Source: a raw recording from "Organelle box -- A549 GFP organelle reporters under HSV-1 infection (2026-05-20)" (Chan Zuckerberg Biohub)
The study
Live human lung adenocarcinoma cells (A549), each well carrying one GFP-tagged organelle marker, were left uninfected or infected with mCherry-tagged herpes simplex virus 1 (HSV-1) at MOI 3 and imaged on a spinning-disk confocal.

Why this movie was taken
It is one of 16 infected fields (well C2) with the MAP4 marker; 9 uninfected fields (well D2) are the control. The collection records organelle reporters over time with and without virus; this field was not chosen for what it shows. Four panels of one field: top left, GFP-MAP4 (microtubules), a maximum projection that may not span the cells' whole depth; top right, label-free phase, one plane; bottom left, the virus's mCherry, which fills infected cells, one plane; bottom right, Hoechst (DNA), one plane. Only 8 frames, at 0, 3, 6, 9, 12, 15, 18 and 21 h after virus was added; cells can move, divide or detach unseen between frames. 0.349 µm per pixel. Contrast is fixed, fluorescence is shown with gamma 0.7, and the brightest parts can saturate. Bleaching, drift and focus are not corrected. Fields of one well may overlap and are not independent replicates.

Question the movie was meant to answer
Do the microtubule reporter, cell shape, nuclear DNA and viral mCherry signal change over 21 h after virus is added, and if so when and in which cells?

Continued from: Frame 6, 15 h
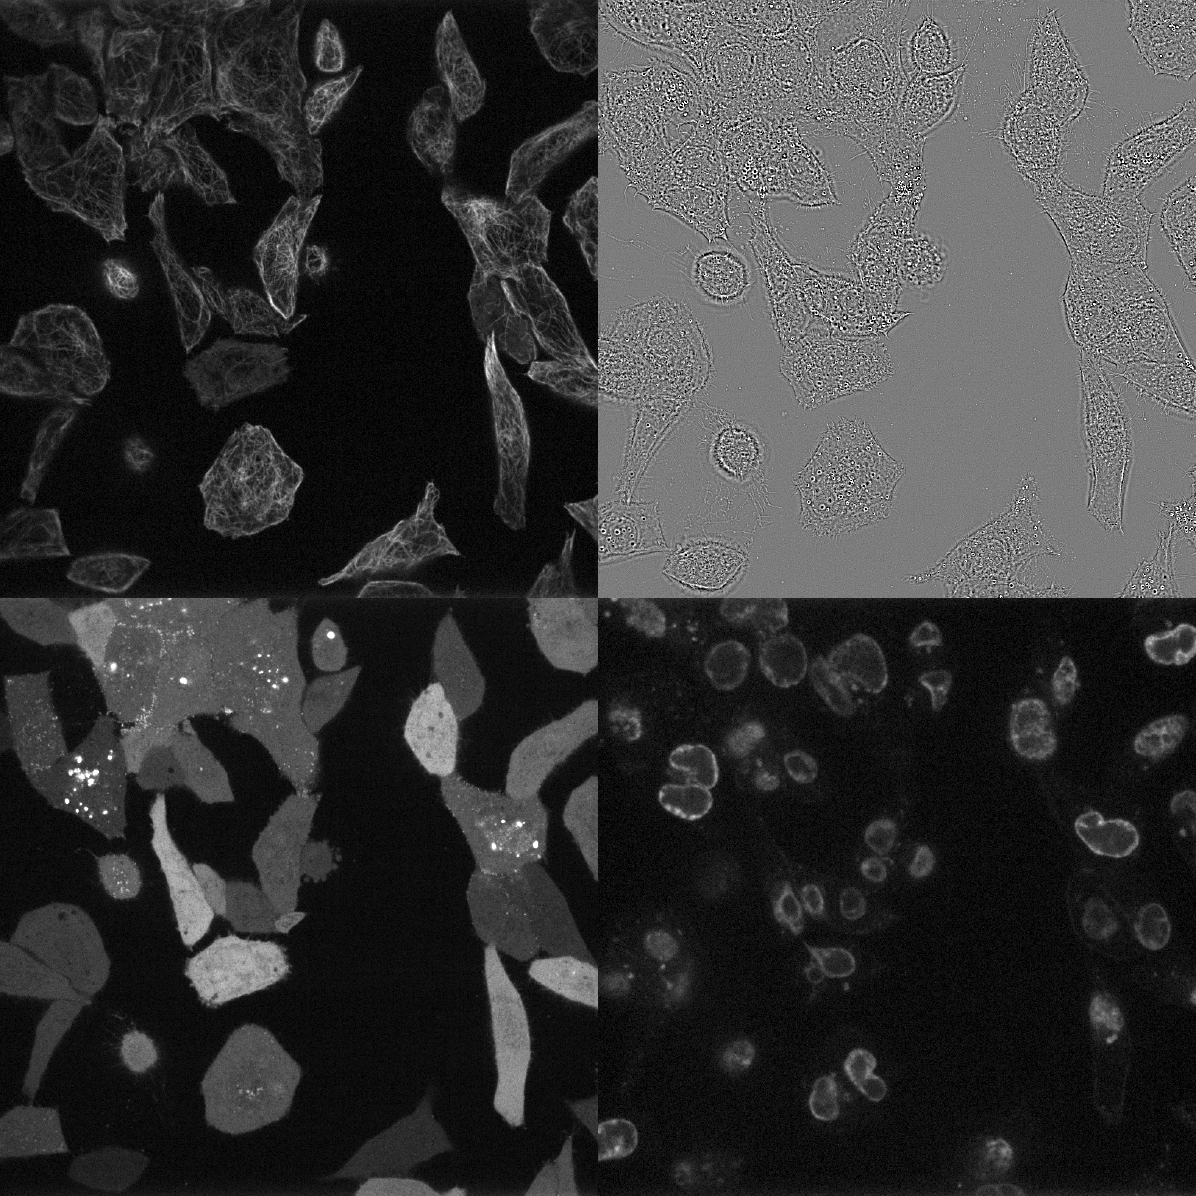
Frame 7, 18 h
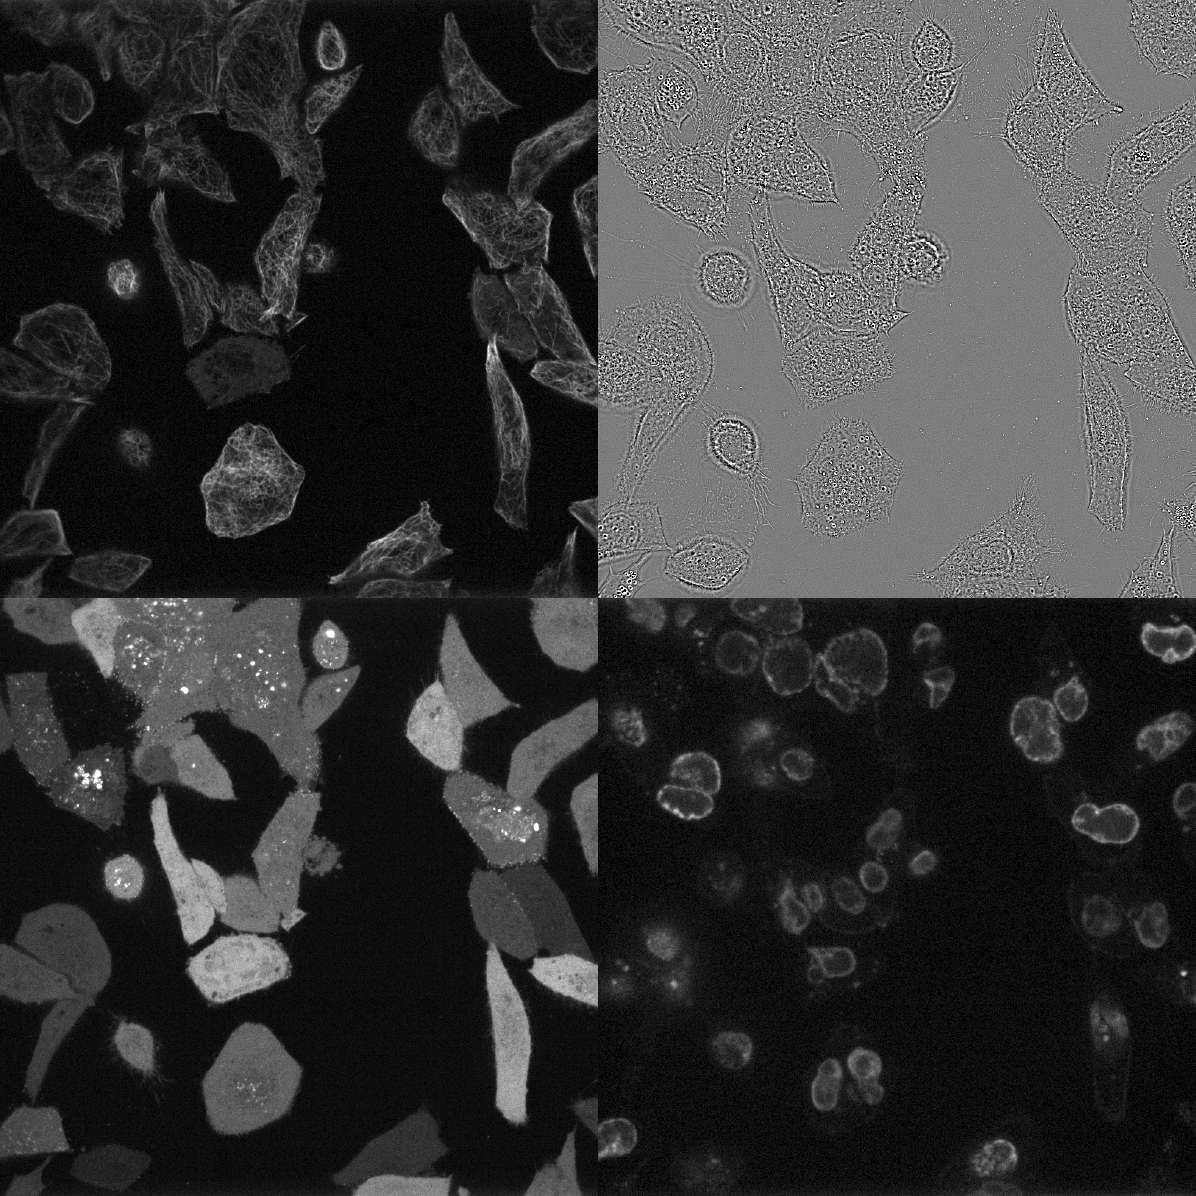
Late infection is now undoing the microtubule network in some cells while others stay adherent and mobile. The moderately positive chain cell has lost nearly its whole network: its GFP is smooth apart from edge filaments and a few short pieces, while its neighbours keep sharp filaments. The rectangular cell has lost its few long filaments as well, and its dim GFP is broken by dark pockets. Microtubule loss and MAP4 detachment both remain possible. By contrast, the polygonal cell keeps a coarse, bright mesh around increasingly lobed nuclei, and the ovoid's late-responding neighbour at the top of the chain has spread into a triangle with abundant filaments as its mCherry rises.

The left island cells are pulling away from the main sheet, leaving mCherry dots in the gap, perhaps on retraction fibres. Large puncta gather centrally in one of them, while the border-tracing puncta in the island thin out, suggesting inward transport, internalisation or fusion of compartments.

mCherry still climbs in late responders. The cell beside the island's spindle, rounded and blebbing since 6 h, now has dark cavities and is possibly dying. The collapsed ball remains tethered but is lengthening again, from about 15 to 19 µm, so its collapse was not final. Hollow, rim-bright nuclei persist.

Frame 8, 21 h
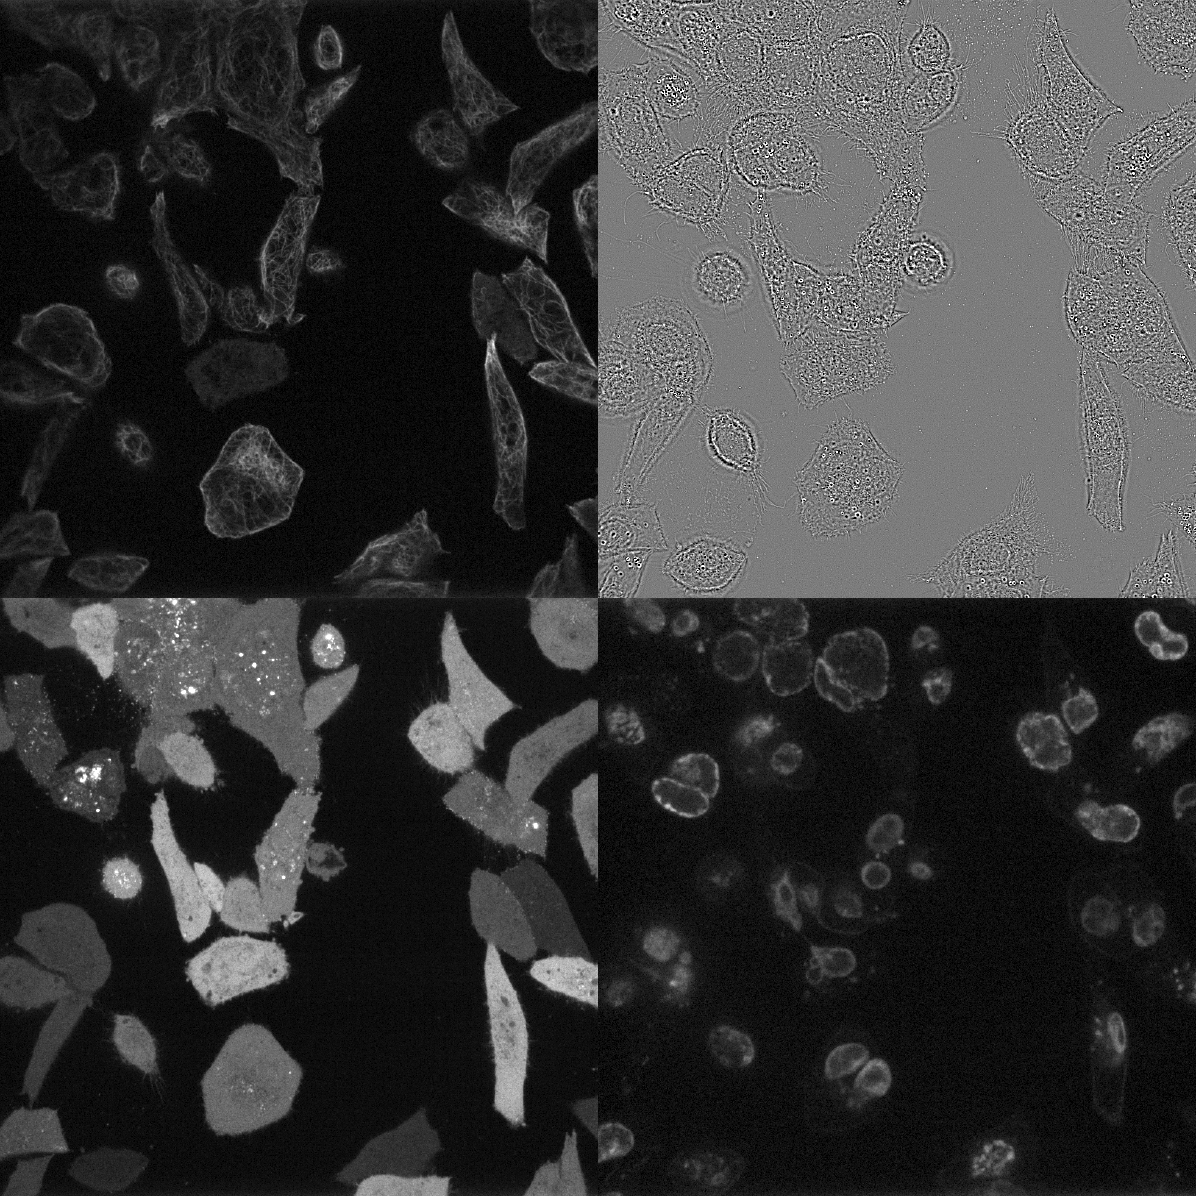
Late infection is now causing more cells to contract, and in most cells microtubules are redistributing rather than vanishing. The wedge-shaped cell at the island's lower edge has shortened into a rounded oval, its MAP4 drawn into a compact, ring-edged mesh as its mCherry rises. In the right-hand chain, the puncta-rich cell has drawn back from the cells below, leaving retraction fibres and mCherry dots in the new gap; membrane left on fibres probably explains those dots.

The polygonal cell stays spread, but its mesh has given way to a dense patch on one side, an edge band and a sparse interior. Its nuclei are smooth ovals again, so the earlier lobing was reversible or partly a focal-plane effect.

The rectangular cell and the diffuse chain cell have almost no filaments yet remain spread: MAP4-network loss alone does not make a cell round up. mCherry puncta grow more prominent in the island's spindle and persist in the polygonal cell. The collapsed ball lengthens further, to about 22 µm. Hollow, rim-bright nuclei persist. Uninfected fields instead fill their gaps and keep textured nuclei, so the chromatin rims and continued loss of contact go with infection; those fields were denser at the start and only one well.

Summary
HSV-1 delivers its genome to the nucleus and redirects the cell into making virus; in other work, it uses microtubules for transport, later disperses them through its protein ICP0 (PMC2882321), and pushes host chromatin to the nuclear edge as replication compartments grow (PMC6832731). At 0 h, MAP4 marked dense filaments in well-spread cells, and no cell showed mCherry. Three cells were faintly positive at 3 h and clearly so at 6 h; most cells were positive by 9 h, and late responders kept brightening, probably reflecting differences in viral dose and start time. Meanwhile the islands opened and cells narrowed from 3–6 h. Chromatin thinned centrally from 6 h, and by 9 h many nuclei were hollow and rim-bright. The microtubule response was mixed: a rectangular cell lost nearly all its filaments by 9 h and never rebuilt its network, a chain cell lost its own stepwise from 12 to 18 h, while the slender early responder kept its filaments to the end. Two rounded cells were present at 6 h, one probably mitotic and one blebbing; clear collapse of an mCherry-rich cell followed at 12 h, yet many strongly positive cells stayed attached at 21 h.

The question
All four readouts change. mCherry appears at 3 h in three cells and is widespread by 9 h; the field's total rise slows after 18 h as the rectangular cell plateaus. Cell narrowing and lost contacts are clear at 6 h, and collapse at 12 h, partly reversed in one cell by 18 h. Nuclear rims begin at 6 h and are prominent from 9 h; Hoechst signal halves by 6 h. MAP4 filaments largely disappear in the rectangular cell by 9 h and the chain cell by 18 h, and rearrange in others at 15–21 h. These changes do not follow mCherry level cell by cell.

Three uninfected fields show no mCherry and essentially no hollow nuclei, keep dividing and fill to near confluence, and two other infected fields repeat the nuclear rims, the persistent gaps and a few spread cells with diffuse MAP4. The chromatin change and failure to fill space therefore go with infection. The controls come from one well, were mostly denser and were often out of focus in the MAP4 channel. They also show early gaps and dim MAP4, so early narrowing and the overall MAP4 dimming cannot be assigned to virus. Three-hour gaps hide exact onsets, and single-plane DNA and mCherry views can miss signal in rounded cells.

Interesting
First, cells can lose MAP4 filaments without rounding. The rectangular cell did so, and so did the chain cell at only about a third of its mCherry. Microtubules may depolymerise, as reported for ICP0, or MAP4 may detach from intact ones. I am confident of the filament loss, not its mechanism. A live tubulin dye beside GFP-MAP4, plus kinase inhibitors, would separate these.

Second, puncta-rich broad cells often have only moderate diffuse mCherry, and in some of them puncta shift from borders toward central clusters. This could reflect virion trafficking, uptake from neighbours or lysosomal disposal. I am fairly sure of the pattern, unsure of its meaning. Frequent imaging with capsid, envelope and lysosome labels would test it.

Third, two of the earliest responders diverge: the slender cell stays spread, whereas the other shrank from about 37 to 15 µm long by 12 h and then lengthened to about 22 µm by 21 h, still tethered. Adhesion strength or viral programme may differ. The divergence is clear, but it is only two cells. Tracking many cells with adhesion and death reporters would test it.

